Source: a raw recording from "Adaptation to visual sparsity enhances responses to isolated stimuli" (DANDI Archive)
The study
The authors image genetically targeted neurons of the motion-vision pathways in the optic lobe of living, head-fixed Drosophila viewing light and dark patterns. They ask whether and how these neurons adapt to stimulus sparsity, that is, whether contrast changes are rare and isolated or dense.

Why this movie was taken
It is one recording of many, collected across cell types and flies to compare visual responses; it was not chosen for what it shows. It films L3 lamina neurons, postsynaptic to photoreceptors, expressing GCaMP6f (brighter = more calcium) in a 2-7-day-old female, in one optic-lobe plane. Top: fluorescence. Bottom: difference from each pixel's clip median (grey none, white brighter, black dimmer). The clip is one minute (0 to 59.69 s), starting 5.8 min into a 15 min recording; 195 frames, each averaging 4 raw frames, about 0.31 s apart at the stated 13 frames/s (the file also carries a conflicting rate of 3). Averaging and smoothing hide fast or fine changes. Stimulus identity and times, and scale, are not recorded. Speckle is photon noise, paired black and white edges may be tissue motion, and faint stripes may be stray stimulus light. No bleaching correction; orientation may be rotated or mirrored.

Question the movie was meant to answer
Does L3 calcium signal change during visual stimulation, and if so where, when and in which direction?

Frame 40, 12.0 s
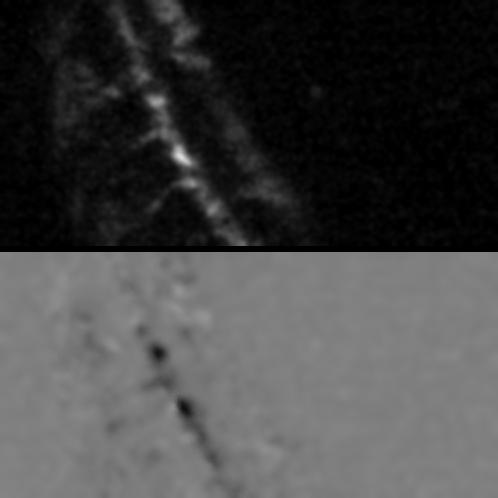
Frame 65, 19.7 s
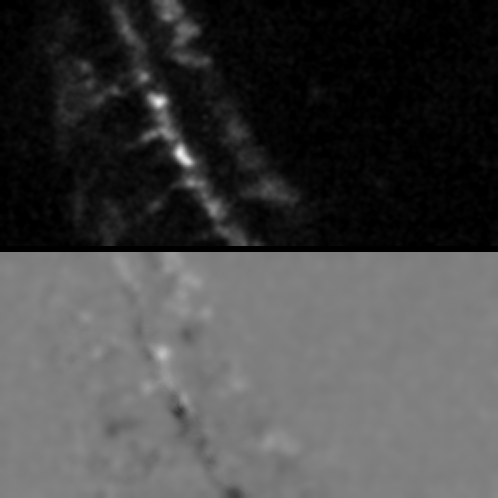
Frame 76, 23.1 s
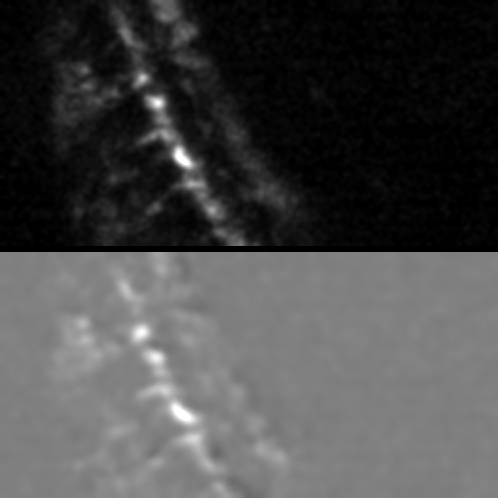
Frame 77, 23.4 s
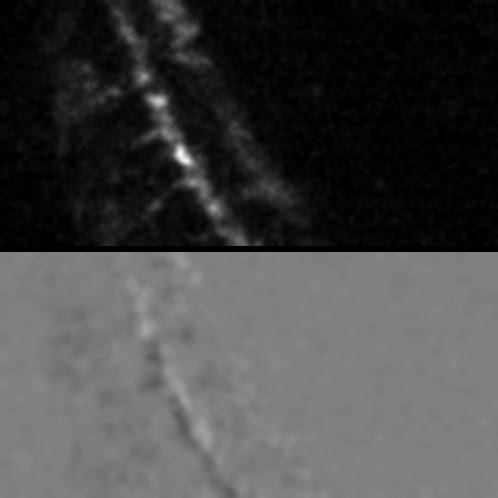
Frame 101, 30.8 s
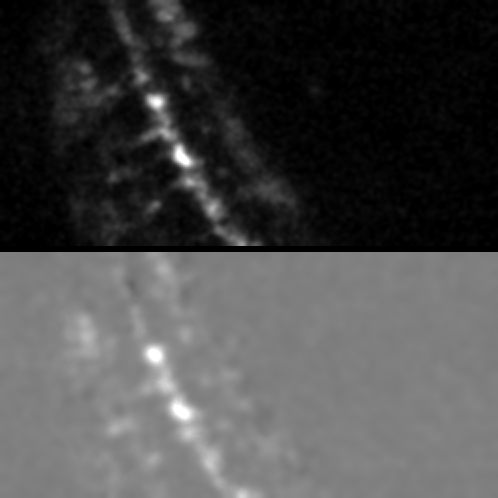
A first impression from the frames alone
Parts of the opposite band look opposite in sign to the row during the slow states. Seen: at many row lows (12.0, 13.5, 16.9, 18.5, 30.5, 39.1 s) parts of the opposite band are slightly above their median. They are patchily below it at several times when the row is high or recently high (0.0, 10.2, 51.1-56.0 s), and below it at the end. It is not strict antiphase: the band gains modestly with the row at 5.2 and 48.3 s. Inference: this could be labelled neurites with opposite polarity, or a slow axial shift that moves one layer into focus as the other leaves. The second reading would weaken the calcium interpretation of the three states, so it matters either way.

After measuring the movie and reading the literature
Neighbouring band drifts slowly, mostly against the row
Beside a bright row of fly visual-neuron endings, 4 of 6 bodies in a dimmer band change slowly by about 10 percent, mostly the other way, but they move against the row at only one of its two switches, and none of 9 such bodies in two other flies does this; the cause is untested.

What decides the cause could not be tested: there is no z-stack, red marker, stimulus record or more than one minute of this fly. What follows is one clip with two switches of the row, plus two other L3 flies.

The row of L3 endings is high until about 11.6 s, low until about 46 s, then high and slowly falling. The first reader saw parts of the neighbouring band doing the opposite. Choosing band bodies by brightness alone, 4 of 6 are slowly anticorrelated with the row, but only 1 of 6 beyond a circular-shift null. The change is about 3-15%, is not noise, and survives without registration. The reader's frames fit in part: 30.5 and 39.1 s well, 12.0 s not.

It is not simple opposite-sign signalling. At the row's fall all 6 bodies brighten, which favours the reader; at the row's rise all 6 also brighten, which does not. Fast correlation is positive in 6 of 6, and 17 small row peaks leave the patches unchanged.

Nor does an axial shift readily explain the row's two levels. Between 11.1 and 12.6 s the row falls from 1.28 to 0.75 of its mean and a bead from 1.67 to 0.29, while band patches change by at most about 13%. A smaller focus or motion change is possible: a blur-like term appears in 7 of 7 high-state windows of the upper band. Against it, the late dimming is mostly a uniform loss with the pattern kept. So the band does not by itself undermine a calcium reading of the row; that is inference.

The strongest evidence against my reading is a lag. In 3 of 6 bodies the band follows the row inverted by 3-6.5 s, r about -0.7, better than a null that searches all lags. This could be a delayed calcium decrease. I still favour a slow baseline change of non-calcium origin (about 50%, plus 10% for a global gain drift) over delayed suppression (27%), because there are only two switches and 0 of 9 bodies in the two other L3 flies show it significantly. 'Artefact' is thus the more likely label, not a demonstrated one.

Averaging and background subtraction could not have produced it; the one-minute excerpt could have made a drift look linked to the row. The record does not mention the band and the paper was not found in PMC. The nearest print result opened, PMC8967382, notes and discards a minority of lamina ROIs of inverted polarity, explained by receptive fields off the screen; that is a different effect.

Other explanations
1) Delayed real calcium lowering after row activity, about 27%. For: lagged r about -0.7 in 3 of 6 bodies, beating a lag-searching null; direct-plus-low-pass model (tau 3-5 s, R2 0.29-0.48) beats all shifts in 3 of 4 patches; brightening at the fall in 6 of 6; late uniform dimming. Against: two transitions in one clip; third upper patch fails (p 0.87); 3 of 6 bodies not significant; 0 of 9 bodies elsewhere.
2) Labelled neurites of opposite polarity, about 8%. For: slow sign in 4 of 6 and sign at the fall. Against: fast r positive in 6 of 6, same sign at the rise in 6 of 6, nothing at 17 row peaks.
3) Axial shift large enough to create the row's high and low states, about 5%. For: the blur-like term tracks the states. Against: from 11.1 to 12.6 s a bead falls from 1.67 to 0.29 of its mean and the row from 1.28 to 0.75, while band patches change by up to about 13%.
4) Global drift in excitation or collection gain, about 10%. For: shared curve across 6 bodies, uniform late dimming. Against: row-side tissue does not show it, but its larger calcium signal could mask 10%, so this is weakly tested.

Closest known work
PMC8967382 (Ketkar et al. 2022, passages opened) is nearest. Same: GCaMP6f in L1-L3 axon terminals; L3 sustained and luminance-tuned; the 0595 L3 driver used (for behaviour; its L3 imaging used MH56). Its Methods say a minority of ROIs responded with opposite polarity, attributed to receptive fields off the screen, and were discarded. Differs: those are stimulus-related reversals; here the change is slow, about 10%, with positive fast correlation. Left as new: only the lagged dimming of 3 of 6 bodies in one fly, cause untested.
PMC7318612 (not opened, abstract only): z-motion artefacts in single-plane imaging and correction with an anatomical marker; mouse.
PMC7485980 (passages opened): slow serotonin-evoked calcium increase in L2; opposite sign, drug applied.
PMC10168698 (passages opened): walking-related global activity with some serotonergic regions inhibited; behaviour was not recorded here.

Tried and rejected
Photon noise: rejected, even/odd slow r 0.96.
Registration artefact: rejected, same signs in 4 of 6 bodies unregistered.
In-plane motion as whole cause: weakens four patches to slow r -0.11, -0.44, -0.27, -0.27 but does not remove it.
Strict antiphase: rejected (1 of 2 switches).
Monotonic bleaching: rejected, the patches rise then fall.
Scattered row light as the negative part: wrong sign; it can explain only the in-phase part, including a spot beside the far patch (slow r +0.96) that lies nearer the row than the brightest bodies.
Data handling: averaging 4 raw frames cannot create changes lasting many seconds; background subtraction leaves a mean of 8 (sd 1.7) units against bodies of 500-1200, too small; the difference from a clip median only sets zero. The one-minute excerpt matters: it holds two switches, so a slow drift can look related to the row by chance.
Earlier suggestive maps: a negative edge in 933 was unregistered and turned positive. Bright-pixel share with slow r<-0.3, zero lag: main 0.10, 833 0.00, 933 0.00, Tm2 0.07; at 4.6 s lag 0.17, 0.15, 0.01, 0.26 (Tm2 has shifts up to 19 px).

